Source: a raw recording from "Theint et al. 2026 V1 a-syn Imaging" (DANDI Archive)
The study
Lewy body dementias involve alpha-synuclein aggregates in cortical neurons and impaired visual perception. The authors injected primary visual cortex (V1) of Thy1-jRGECO1a mice with alpha-synuclein pre-formed fibrils, which seed aggregates, or a control solution, then imaged the awake mice through a cranial window over the following months.

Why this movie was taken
It is one of many recordings of spontaneous and visually evoked activity. Mouse 458, awake and head-fixed, faces a black screen 6 months after injection; the file does not say which injection it got. Upper layers of V1; jRGECO1a (red indicator, shown in grey) brightens when neurons and their processes fire and does not report aggregates. Left: fluorescence. Right: dF/F in the same field against each pixel's 30th percentile in this clip, 0% (black) to +90% (white); faint flickering grain is photon noise. Pixels 1.1 µm, each panel about 410 µm wide. Raw rate 10 Hz, 4 frames averaged, so 0.4 s per frame; 0 to 59.6 s, an excerpt (raw frames 1175-1774 of 3000). Frames rigidly aligned; motion in depth remains, bleaching uncorrected. Smoothed; brief events are blurred by averaging. No stimulus events. Nobody chose the clip for its content; it may be uneventful.

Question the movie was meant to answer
Which neurons and processes are active without visual stimulation, how often, and are they active separately or together?

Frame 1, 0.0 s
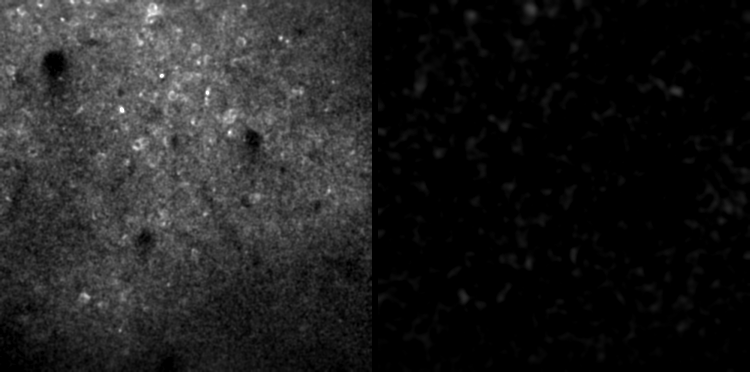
This is a network of excitatory pyramidal neurons in the upper layers of visual cortex, and at this moment it is close to its resting calcium level. The Thy1 promoter drives jRGECO1a mainly in pyramidal cells. Several somata appear as small rings because the sensor fills the cytoplasm and is kept out of the nucleus by a nuclear export signal [PMC6181368], while the haze between them is neuropil, the mesh of dendrites and axons. The round dark gaps are probably blood vessels cut in cross-section, which hold no indicator. The few compact, steady-looking bright spots may be unresponsive sensor stored in lysosomes, known for jRGECO1a [PMC4846379], or lipofuscin; they need not be firing cells, and they cannot be read as synuclein aggregates.

When a pyramidal cell spikes, calcium enters through voltage-gated channels and the sensor brightens quickly. In V1 of such mice it then halves in about 0.11 to 0.18 s [PMC6181368], so a short burst can come and go within one or two frames here. With the screen black, such activity would have to come from recurrent cortical input, thalamus and arousal or movement signals. The recording asks which cells do this, and whether alone or together.

Now dF/F is near zero almost everywhere. The faint patches, slightly stronger at a few spots near the upper edge, hardly exceed noise, so no cell is clearly firing and no population event is under way.

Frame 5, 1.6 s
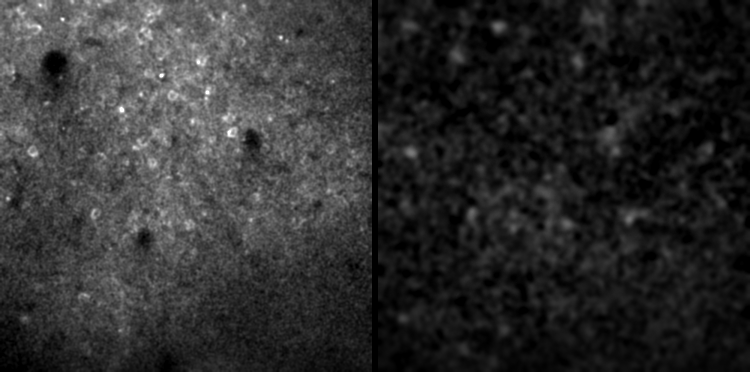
The network is leaving its quiet state, and the rise is mostly shared: by 1.6 s weak dF/F covers nearly the whole field, as neuropil fluorescence climbs by about 10% from 0.8 s. It appeared first as a diffuse increase in the half of the field farther from the brightest tissue at 1.2 s, then spread within one 0.4 s step. Many dendrites and axons receiving common input would look like this; in other recordings of mouse V1, neuropil fluctuations not locked to a stimulus are coherent over at least 200 µm [PMC5519560].

A few compact spots came up before or with this background. One soma-sized spot began faintly at 0.8 s, peaked at 1.2 s and was weaker by 1.6 s, so it is a candidate for one cell firing briefly.

The tissue also moved slightly, since some rings beside the central vessel change their contrast. Across the field, however, most rings keep their pattern, and the small fixed puncta do not brighten with the neuropil. A change of plane or of illumination is therefore unlikely to be the main cause of the spread, and shared calcium in fine processes is the better reading.

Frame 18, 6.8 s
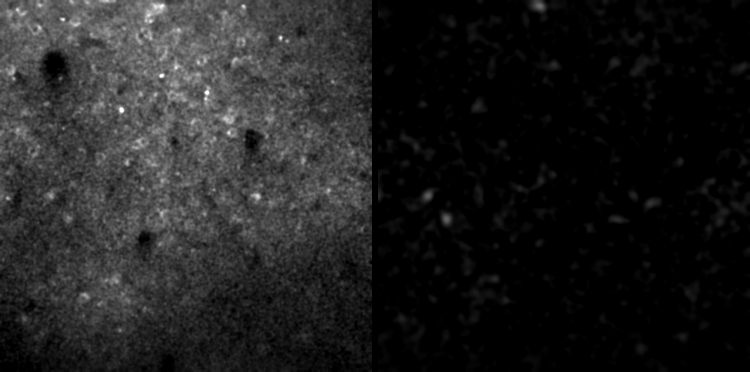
Individual pyramidal cells now fire briefly and mostly at different times. A soma at the edge of the lower vessel is strong at 2.0 s. The soma beside the central vessel fills with sensor signal at 2.4 s, fades by 3.2 s and rises again at 4.4 s, so it bursts at least twice. Two other somata stand out together from 3.2 to 3.6 s and are weak or lost by 4.0 s. A more lateral cell peaks at 4.8 s, just after the vessel-side cell's second rise. At 6.0 s a corner cell lights strongly, with a weaker adjacent pair far from it, although a small displacement of the tissue makes that frame less certain. Such quick rise and fall probably reflects short spike bursts followed by calcium clearance. Two cells sharing a frame may have had common input, but one coincidence cannot show it.

By 6.8 s dF/F falls almost everywhere, with neuropil fluorescence about 6% lower than one frame before. The familiar rings, including those beside the central vessel, keep their outlines and the compact puncta keep their brightness. This favours calcium falling together in dendrites and axons over a shift in depth, so the quiet at 6.8 s is probably real.

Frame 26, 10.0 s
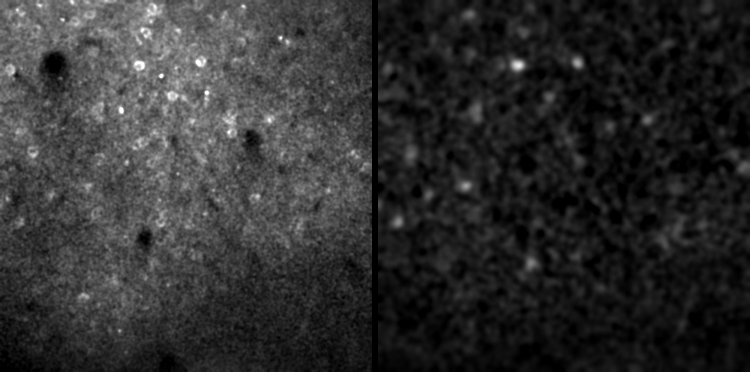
Firing stays sparse and mostly staggered. After a near-silent stretch at 7.2 to 7.6 s, one pyramidal soma in mid-field floods with bright sensor signal at 8.0 s, with a weaker neighbour touching it. Both fade by 8.4 s, as a separate cell lights, and no active cell remains at 8.8 s. Neighbouring rings look much the same from 8.0 to 8.4 s, so this is probably a real spike burst followed by calcium clearance. The neighbour may share input, or its signal may be spill-over from the bright cell.

One cell near the lateral edge seems to fire repeatedly: its spot is weak at 6.8, 8.0 and 8.4 s, strong at 9.6 s, and faint again at 10.0 s.

At 10.0 s several somata brighten together, two strongly, while the neuropil rises by about 7% in one frame. The rings as a group are no sharper than before, so a depth shift exposing more cells is not needed to explain this. A brief shared input, raising calcium in fine processes and pushing a few cells to fire, is plausible; with one event and no record of input it remains a guess.

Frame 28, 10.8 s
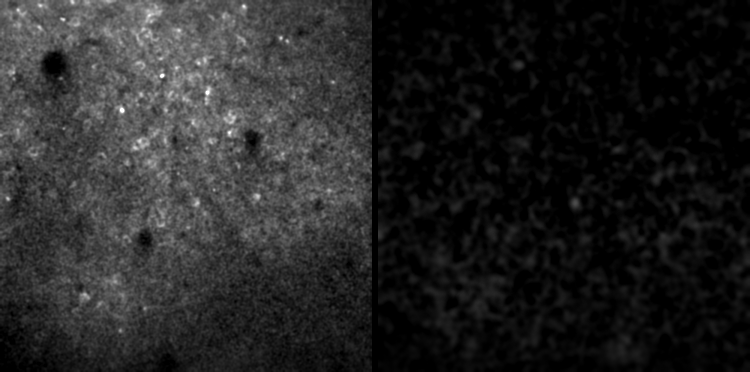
The two somata that stood out at 10.0 s now follow different time courses, which supports real calcium signals. By 10.4 s one has dimmed clearly while its partner holds nearly steady. The first probably stopped spiking and was clearing calcium, while the second had a longer or later burst. Overlapping activity is therefore plausible, but tight synchrony is not shown. Most of the weaker cells lit at 10.0 s lose their signal by 10.4 s.

By 10.8 s both somata are back to resting brightness and the neuropil has settled too. Other rings, such as the pair beside the central vessel, remain as well defined as usual, so the fall is probably calcium clearance and not loss of the plane. With a half-decay near 0.11 to 0.18 s in V1 of such mice [PMC6181368], 0.4 s is enough for it. Several compact puncta stay bright throughout, fitting stored sensor or lipofuscin better than firing. One weak new mid-field spot may be a cell firing or one entering the plane.

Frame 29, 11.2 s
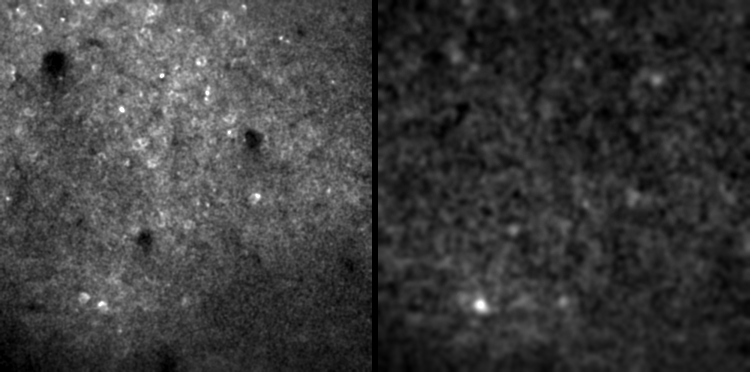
The whole neuropil brightens in one step, and one pyramidal soma fires a burst within it. Between 10.8 and 11.2 s fluorescence across the field rises by about 15%, one of the largest one-frame jumps so far, while the rings keep their pattern and the compact puncta do not brighten. Movement in depth should have changed the rings and stronger illumination should have raised the puncta, so calcium rising together in many dendrites and axons is the better explanation. It may reflect a shared input, perhaps with arousal or movement, but nothing here records the mouse's state.

The active soma lies far from the brightest tissue. It goes from indistinct to a compact bright body, with dF/F near the top of the +90% scale, while the soma beside it rises little, so calcium entry in that one cell stands out from the shared rise. A few other somata brighten only faintly. Fine processes can thus be recruited broadly while few cell bodies fire strongly.

The weak mid-field spot from 10.8 s is gone, which a brief transient or a local movement could explain.

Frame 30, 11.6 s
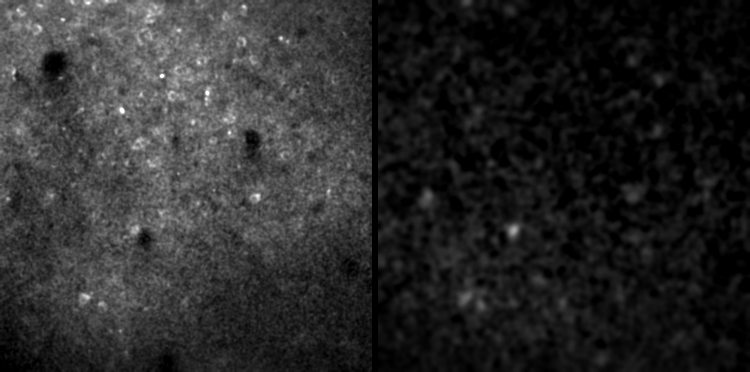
The shared neuropil rise is already over, and the pyramidal soma that burst with it is losing its signal. By 11.6 s field fluorescence has fallen back by about 10%, and the cell is only a faint ring with weak dF/F, while the soma touching it stays visible. That local contrast supports a brief burst followed by calcium clearance. A fall this large in 0.4 s fits the sensor, whose half-decay in V1 of such mice is about 0.11 to 0.18 s [PMC6181368], although 0.4 s frames are too coarse to time it.

A different soma, at the edge of the lower vessel, goes from a weak spot to the strongest in the field. It probably fired just as the neuropil around it darkened, and it is the cell seen at 2.0 s, so it has now been active twice. A weaker spot near the lateral edge matches the cell that was strong at 9.6 s.

The rings as a group keep their pattern from 11.2 to 11.6 s, so these changes need no shift in depth. One soma fading as another rises is consistent with staggered firing, but one pair does not establish it.

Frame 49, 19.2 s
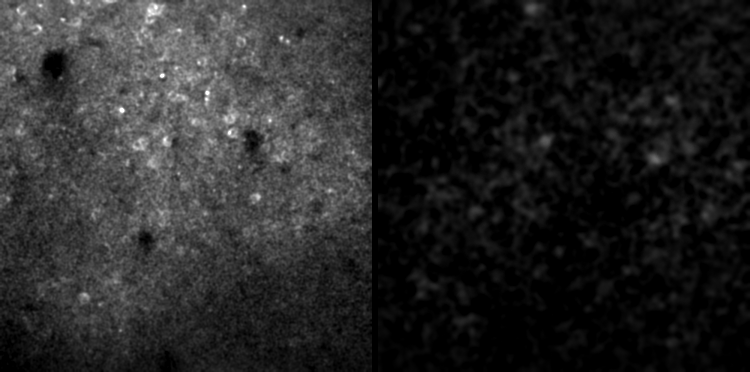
Pyramidal cells keep firing sparsely, and two near neighbours above the large vessel give the clearest sign of separate activity. One is brightly filled from 13.2 to 14.0 s, falls, bursts again at 15.6 s and is modest by 16.8 s, when the soma beside it, nearer the corner, floods with signal. That second cell stays high to 17.6 s and has faded by 18.0 s. Field-wide dF/F is low at 13.6 and 16.8 s, so bursts in single cells explain these peaks well.

At 15.2 s several scattered somata, including a close pair, brighten together as the neuropil rises. The rings keep their pattern, so shared input is more likely than depth motion. The soma beside the central vessel, active at 2.4 and 4.4 s, is moderately raised from 17.2 to 18.0 s; by 19.2 s its ring persists while its dF/F is weak, again fitting decay after firing.

The lower-vessel cell from 11.6 s is silent at 12.8 s, when dF/F is low across the field but the rings remain, and returns weakly at 14.0 s. By 19.2 s only faint candidates remain.

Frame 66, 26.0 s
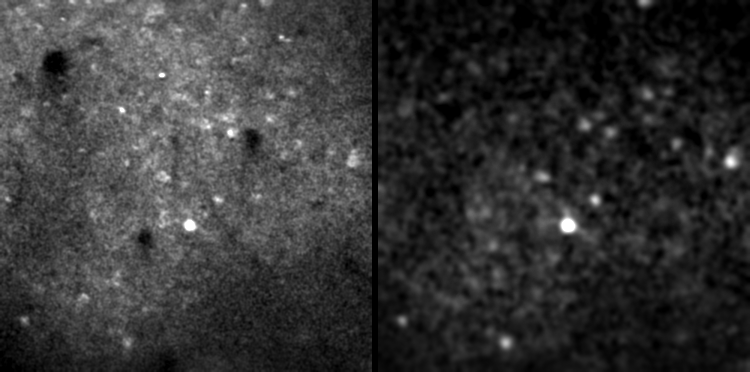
One pyramidal soma near the lower vessel is now the strongest signal of the clip so far. Indistinct at 24.8 s, by 26.0 s it is a solid bright body with dF/F at the top of the scale. A strong spike burst would do this, and faint strands leaving it may be its dendrites. But many familiar rings blur or vanish as other bodies appear, more than at any earlier moment, so the brain has probably shifted in depth, perhaps as the mouse moved, and a brightly filled cell entering the plane remains possible. The same doubt covers the lateral-edge soma, several weaker ones and the neuropil rise, so this is not yet evidence of synchrony.

Before that, firing was sparse and staggered. A soma near the large vessel lit at 20.4 s and was gone by 21.6 s. Another, touching the lower vessel, lit at 22.0 to 22.4 s, was a trace at 23.6 s, rose again at 24.0 s and lost its dF/F by 24.8 s. Nearby rings persisted, so brief firing and calcium clearance fit these better.

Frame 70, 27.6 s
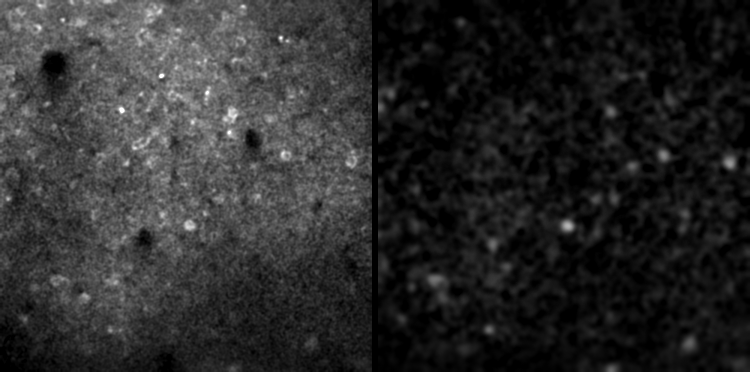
The soma near the lower vessel probably fired a long or repeated burst. Its dF/F stays at the top of the scale from 26.0 to 27.2 s while surrounding somata come and go, then drops sharply by 27.6 s, leaving a dimmer but recognisable body. This makes sustained calcium elevation more likely than a permanently bright cell crossing the plane. Clipping hides any earlier decay, and rings sharpen elsewhere at 27.6 s, so refocusing may have hastened the fall. The strands I called possible dendrites last only one frame, so that reading is weak.

Other cells follow different courses. The small bright neighbour has almost gone by 26.4 s, while the lateral-edge soma holds to 26.8 s and then weakens. A soma near the central vessel peaks at 27.2 s and is fading by 27.6 s, as another emerges as a ring. This favours overlapping but separate firing over a population burst, though depth motion could explain the weaker changes. The neuropil has returned close to baseline.

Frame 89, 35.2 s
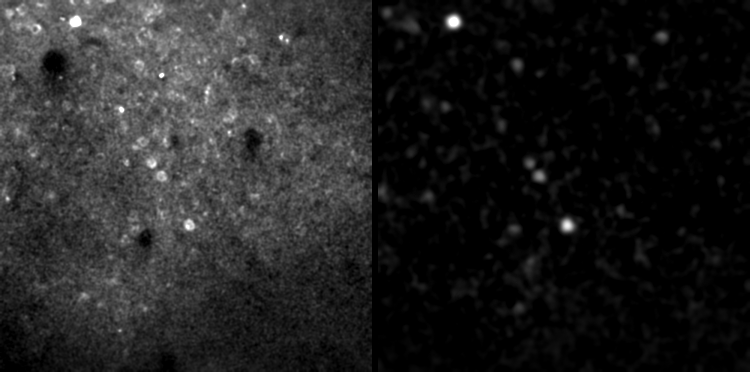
Spontaneous firing stays sparse but produces one clear overlap, and the pyramidal soma near the lower vessel is a repeat burster. After falling by 28.4 s, it is at the top of the dF/F scale from 29.6 to 30.4 s while the neuropil stays dim, fades through 31.2 s, is lost at 32.8 and 34.0 s, and is strong again at 34.8 and 35.2 s. It rises at the same place each time, and other rings persist at 28.8 and 32.8 s despite the field-wide dip at 28.8 s, so bursts with calcium clearance between them fit well and the silences are probably real.

At 30.8 s the soma beside the central vessel, a more lateral one and one beside the large vessel all become strong within one frame, with several weaker cells and a neuropil rise. The plane is unchanged, so calcium entry in several cells is the best reading. The first two stay high to 31.2 s. They were also both active at 4.4 to 4.8 s and may share input, but two coincidences are weak evidence.

By 35.2 s a soma above the large vessel, weak at 32.8 s, has filled with signal against a low background. Its neighbour peaked at other times. A touching mid-field pair brightens modestly.

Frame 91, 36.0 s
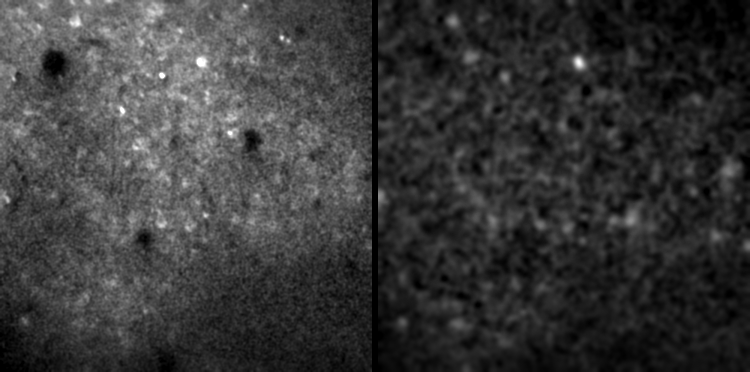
The active pyramidal cells clear their calcium together, and then the tissue moves. By 35.6 s the repeat burster near the lower vessel has dropped from strong to weak dF/F, and the mid-field pair almost to background. The soma above the large vessel fades more slowly, while its neighbour brightens modestly, so the two may briefly overlap. The rings as a group keep their pattern at this step, so these falls are probably real decay after bursts that ended at about the same time.

At 36.0 s a different soma appears as a compact bright body with high dF/F, where no clear cell was visible at 35.6 s. It may have just fired, or a filled cell may have entered the plane.

The neuropil rises across much of the field, which could reflect shared input to dendrites and axons. However, familiar rings vanish, as they did at 26.0 s, and small spots below baseline dot the dF/F, some where ring-shaped somata had been. That favours a real depth shift, so a network event is not shown.

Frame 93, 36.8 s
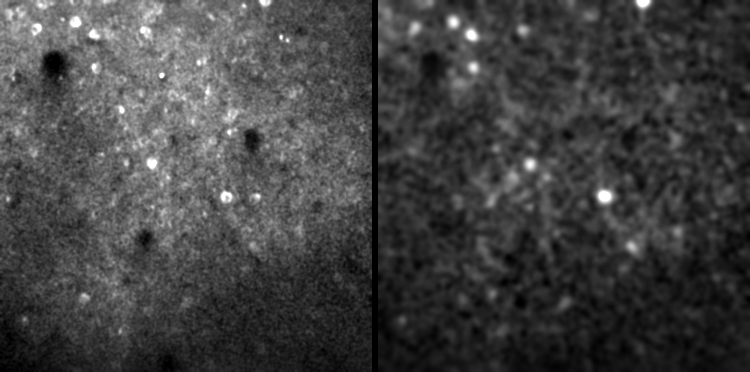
Several pyramidal cells are bright in the same frame, but the tissue is still displaced, so this is only a candidate for overlapping firing. By 36.8 s a cluster of somata near the large vessel, one at the adjoining tissue edge and two in mid-field show strong dF/F, one at the top of the scale. The familiar rings remain less complete than usual, as at 36.0 and 36.4 s, so the plane has not returned and each cell's baseline is uncertain. Even so, the ring beside the brightest cell is crisp and shows almost no dF/F, so refocusing alone does not explain that cell. Calcium was probably already high in it. The shift hid the onsets, so the cells may have fired at different moments. The neuropil is about 15% above its clip average, higher than at any earlier frame, from movement, shared input or both.

The soma that appeared at 36.0 s stays bright at 36.4 s and is gone by 36.8 s. A filled cell passing through the plane is likely, though it may have been active too, since a cell at the same place was lit at 10.0 s.

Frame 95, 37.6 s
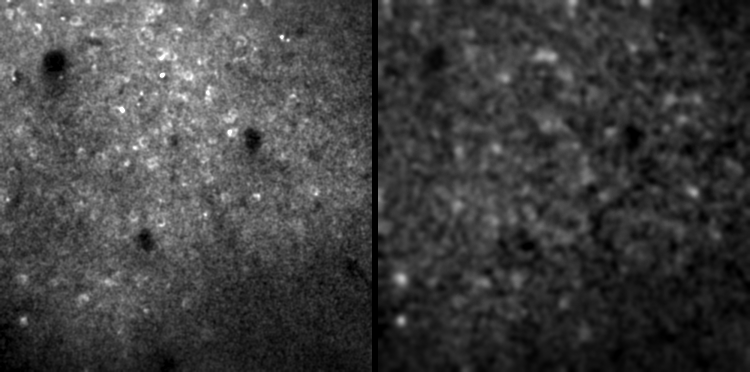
The overlapping activity of 36.8 s breaks up unevenly while the tissue is still moving. By 37.2 s most of the cluster near the large vessel and the bright mid-field soma have dropped to weak dF/F, while the brightest soma and the one at the tissue edge remain strong. Different burst lengths could produce this, but rings and even compact puncta smear in this frame, so motion contributes.

By 37.6 s the brightest soma has fallen to background and its body is lost, although the ring beside it is still visible. Calcium clearance could do this within 0.4 s, as jRGECO1a halves in about 0.11 to 0.18 s in V1 of such mice [PMC6181368], but the cell may also have left the plane. Other rings look crisp in places, yet the overall pattern still differs from the usual one, so this is an unfamiliar depth with mostly quiet cells. The neuropil stays about 15% above its clip average. My case at 36.8 s therefore remains weak, because some of those somata may have been exposed by movement.

Two neighbouring corner somata are now among the strongest. One was already faintly lit and brightens, while the other newly appears; they may be firing together, but refocusing could also raise both.

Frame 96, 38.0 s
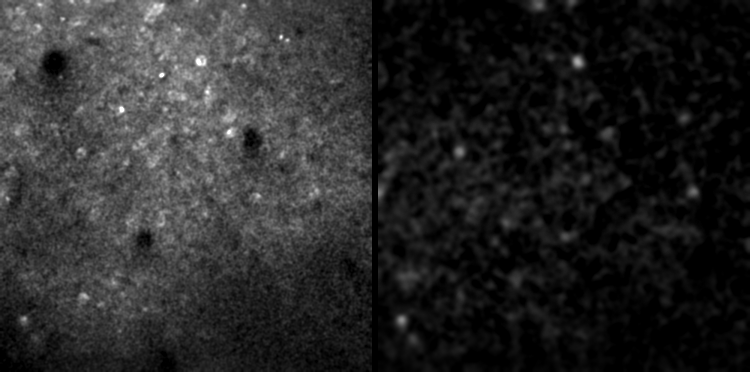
The tissue is returning toward its usual plane, and the high neuropil signal of the last two seconds goes with it. By 38.0 s neuropil fluorescence has dropped by about 13% within 0.4 s, while the ring pattern is closer to normal than at 37.6 s. The fall therefore marks the end of the displacement, with any shared calcium signal ending at the same time; the two cannot be separated here.

Two pyramidal somata stand out against this fall. One, in the brightest tissue, goes from indistinct to a compact bright body with high dF/F. It lies where a soma appeared at 36.0 and 36.4 s as the tissue moved away, so it is probably the same cell, seen again as the brain moves back through an intermediate depth, although new firing is possible. The other, toward the lateral side, keeps its ring and its contrast while its surroundings darken, so its calcium is probably raised.

The two corner somata now separate. One stays bright in dF/F, so its calcium is probably still high, while the other fades to a diffuse trace along with its body. Loss of focus could explain that fade, so their shared brightness at 37.6 s remains weak evidence of joint firing.

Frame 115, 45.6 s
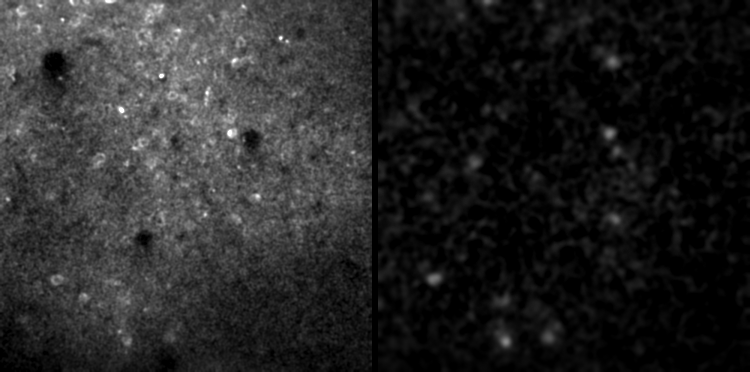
Sparse, mostly staggered firing continues, and the soma beside the central vessel is the clearest case. By 44.4 s it is brightly filled, with dF/F at the top of the scale; by 45.6 s it has dimmed but remains a compact body beside the same vessel, which suggests a spike burst followed by calcium clearance. It was active at 2.4, 4.4, 18.0 and 30.8 to 31.2 s too, at the same place, so it is a repeat burster.

Other cells peak at different times. A soma toward the upper edge is strong at 40.8 s. The soma above the large vessel, the cell already seen at 13.6 s, floods with signal at 41.6 s and stays high at 42.4 s, when its neighbour and a distant cell are strong as well. By 43.2 s its dF/F is nearly gone while its ring persists. The neighbour and the distant cell remain high at 43.2 s and a mid-field soma joins them, so bursts overlap without starting together.

At 45.6 s several somata near the lower field edge are bright against dim neuropil, one having peaked at 45.2 s. They may share input. At 39.2 s dF/F was low almost everywhere although the rings were in place, so that lull was probably real.

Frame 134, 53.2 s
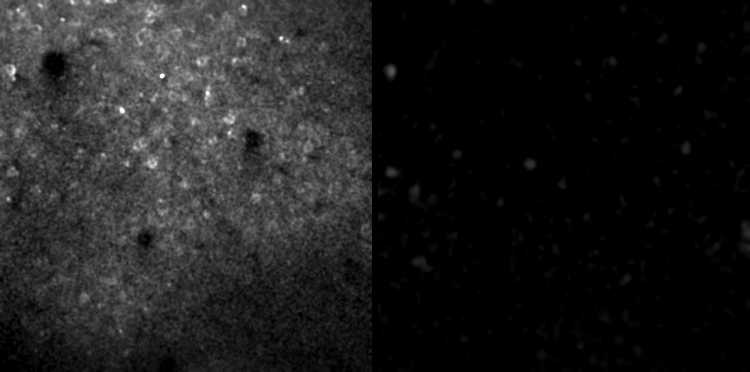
Two pyramidal somata close together beside the central vessel reach high calcium at different times. The one I followed at 45.6 s rises again by 46.8 s, with a faint curved strand that may be its dendrite, and is down to weak traces by 48.0 s. At 52.0 s the soma just above it, a quiet ring at 46.8 s, is at the top of the dF/F scale. A strong spike burst fits, since the background rises only weakly. By 53.2 s its ring remains with almost no dF/F, suggesting calcium clearance. The two signals lie about 22 µm apart and can be told apart: the bursts at 2.4, 4.4, 30.8, 44.4 and 46.8 s all come from the lower cell, while the upper one fired at 27.2 and 52.0 s. The lower cell is therefore a true repeat burster.

From 48.8 to 49.2 s almost no soma is active and the neuropil is low while the rings stay in place, a real lull. A brief displacement at 52.4 s exposes other bodies, and a soma beside the large vessel is strong at 52.8 s. The field-wide low at 53.2 s leaves the rings intact, so it is probably another quiet moment with few weakly raised cells.

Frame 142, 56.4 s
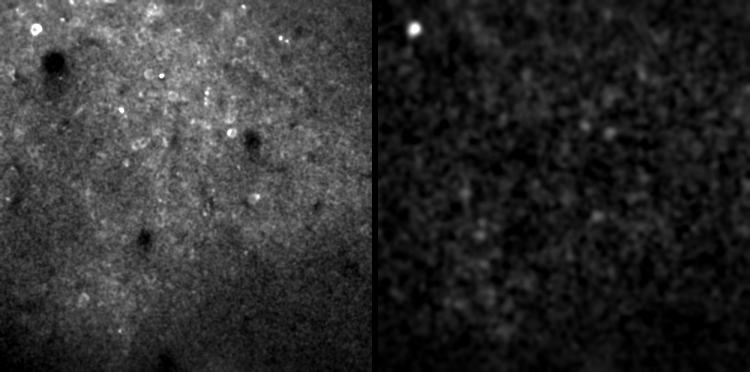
Single pyramidal cells continue to burst one after another. The soma near the lower vessel, at the same place as the earlier repeat burster, is indistinct at 53.6 s but brightly filled at 54.4 s, and its dF/F is still at the top of the scale at 54.8 s. At 54.4 s a curved strand leaves it in the direction of one seen at 26.0 s, so this is probably one of its dendrites. By 55.2 s it is clearly weaker, yet it remains a recognisable body against similar neuropil, so calcium clearance after a strong burst fits well. By 56.0 s it is dim again, as it usually is between bursts.

The soma above the large vessel, the cell active at 13.6 and 41.6 s, is a modestly raised ring at 56.0 s and reaches the top of the scale by 56.4 s. Its surroundings rise far less, which favours new calcium entry, as the neuropil climbs by about 7% with the rings largely in place.

The two strong signals do not overlap in the frames, so separate firing is more likely here than a population burst. Weaker companions, including an upper-field soma at 54.8 s and one beside the central vessel at 56.4 s, do not establish shared input.

